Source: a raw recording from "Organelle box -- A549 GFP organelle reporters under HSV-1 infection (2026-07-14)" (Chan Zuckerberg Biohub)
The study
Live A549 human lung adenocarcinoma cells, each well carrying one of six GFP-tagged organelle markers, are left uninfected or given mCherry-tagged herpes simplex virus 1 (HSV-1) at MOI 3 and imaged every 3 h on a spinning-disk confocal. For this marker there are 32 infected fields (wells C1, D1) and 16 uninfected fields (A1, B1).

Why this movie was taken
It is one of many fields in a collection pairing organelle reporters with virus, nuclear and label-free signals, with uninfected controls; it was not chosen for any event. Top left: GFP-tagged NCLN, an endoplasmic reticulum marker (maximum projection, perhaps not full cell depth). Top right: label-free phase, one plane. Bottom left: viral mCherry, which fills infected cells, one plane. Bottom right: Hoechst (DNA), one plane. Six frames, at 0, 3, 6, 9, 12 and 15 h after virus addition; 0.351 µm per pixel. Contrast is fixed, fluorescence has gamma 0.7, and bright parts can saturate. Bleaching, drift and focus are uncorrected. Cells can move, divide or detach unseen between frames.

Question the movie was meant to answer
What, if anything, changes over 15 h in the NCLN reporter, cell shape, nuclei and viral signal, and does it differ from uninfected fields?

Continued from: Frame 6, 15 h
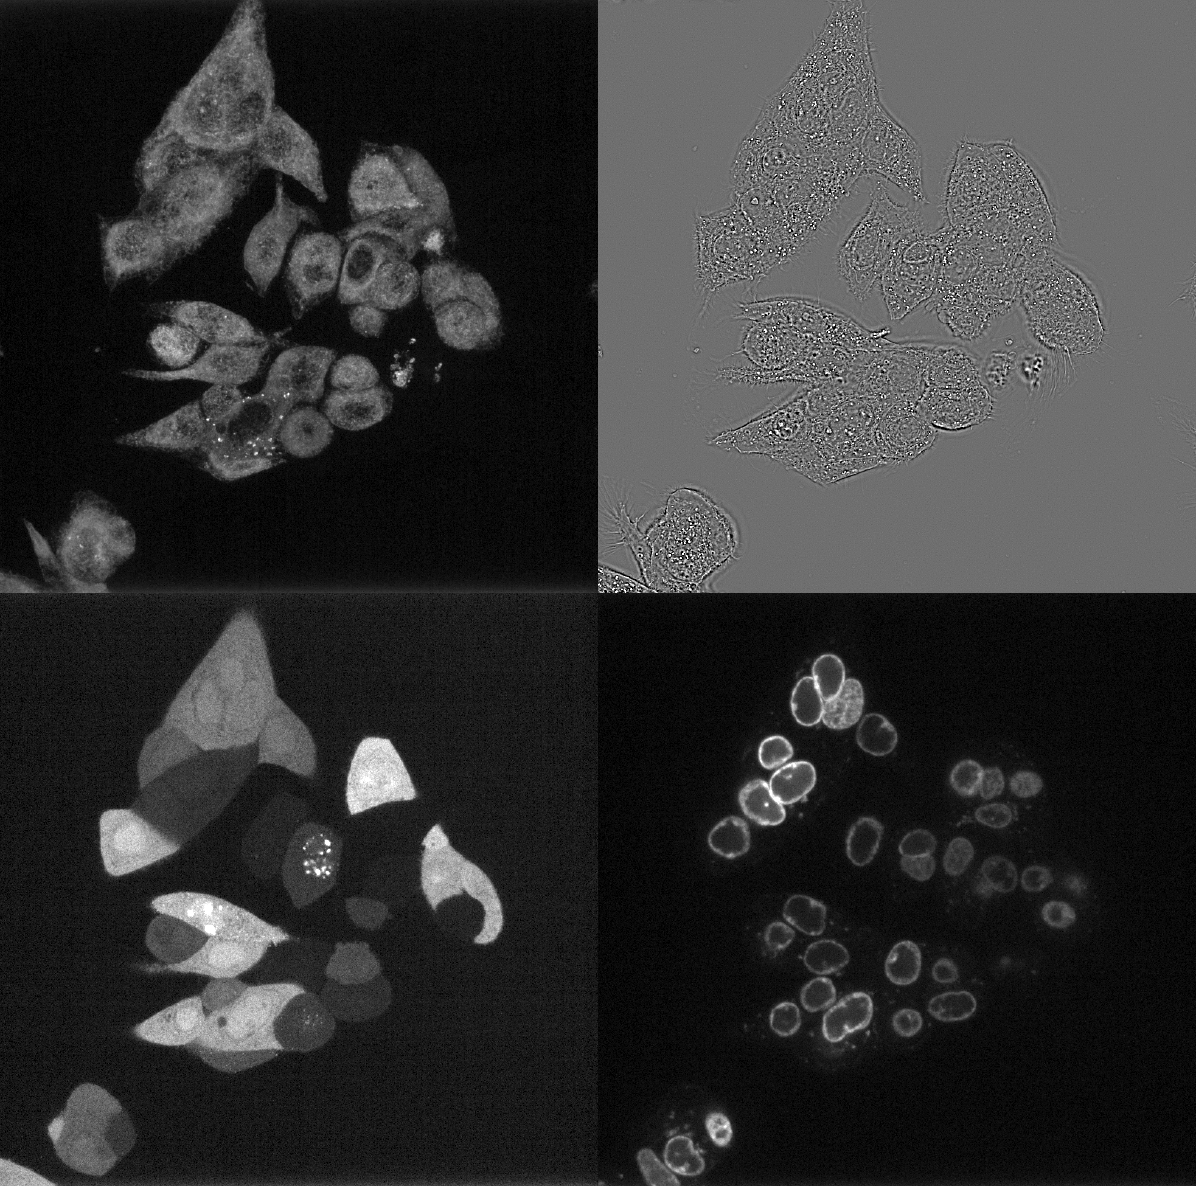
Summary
HSV-1 delivers its genome to the nucleus of an A549 cell, turns that nucleus into a viral replication site, and depends on the host ER for its envelope glycoproteins. At 0 h the cells form a flat, cohesive island, with textured nuclei, mesh-like NCLN and no diffuse mCherry. By 3 h about three cells express faint mCherry, the first nuclei have chromatin rims, and cells across the island draw in. From 6 to 9 h expression strengthens and spreads, and adhesion loss splits the island into lobes. From 12 to 15 h most remaining cells gain mCherry, and hollow-rimmed nuclei become widespread, probably because replication compartments displace host chromatin. The staggered timing fits unequal viral dose or cell state, with second-round infection possible late on. Cells narrow, round or re-spread by different routes, and NCLN-bright debris suggests some die. NCLN stays mostly diffuse but dims more than in uninfected fields, and its nuclear hollow fills in, so the nuclear takeover is far more obvious than any ER disruption.

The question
This movie, set beside three uninfected and two further infected fields, largely answers the question. Viral signal rises from none at 0 h to about 90% of the cell-covered area at 15 h; uninfected fields stay dark. Rimmed nuclei rise from roughly 12% at 0 h to 54% at 9 h and 76% at 15 h, but stay at or below about 11% without virus. The area covered by cells falls by 38% here and by 40 to 49% in the other infected fields, while it grows by 29 to 41% in uninfected fields, whose cells stay joined and divide; no mitosis is seen here. Retraction and separation are therefore associated with virus, even in cells still dark for mCherry. NCLN shows no consistent reorganization of its mesh. Its signal per area falls by about 40% in infected fields and 13 to 29% in uninfected ones, so bleaching explains only part; reduced host synthesis, or ER lying outside the projected depth of thickened cells, could explain the rest. The ratio of NCLN over nuclei to that around them rises from 0.62 to 0.92 here but does not rise in the controls, probably because rounded cells project ER over the nucleus. The punctate cell had its puncta before infection could act, and uninfected fields contain similar cells. Infected and control fields come from different wells, so well effects are not fully excluded.

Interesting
1. Viral replication may be uncoupled from reporter level. The elongated cytoplasm at the upper left brightens slowly from 9 to 15 h but ends at only about 15% of the left-edge cell's signal, although its nuclei are strongly rimmed. Late gene expression may be restrained, or the reporter diluted. I am fairly confident of the mismatch, not its cause. Staining ICP4, ICP8 and a late glycoprotein, with viral-genome FISH, would test this.

2. Nuclei that seem to share cytoplasm may be converted at different times. In the top cell two nuclei are rimmed and one stays textured from 9 to 15 h, with nearly equal mCherry over all three, and a central cell likewise pairs one rimmed with one textured nucleus. These could be syncytia or binucleate cells with nucleus-by-nucleus replication, or overlapping cells. Confidence is moderate; membrane labelling, z-stacks and mixed-colour cells would decide.

3. mCherry forms growing inclusions inside nuclei. In the dim central cell foci appear by 6 h, and nearly all lie within its two nuclei, where their total area grows from about 10 to 70 µm² by 15 h (late foci saturate, so this is approximate). Their position argues against lysosomes. Some fluorescent tags on the capsid protein VP26 aggregate in the nucleus (PMC3432071), but which viral protein is tagged here is not stated, so identity is a guess. Co-staining capsid protein and ICP8 would test it.

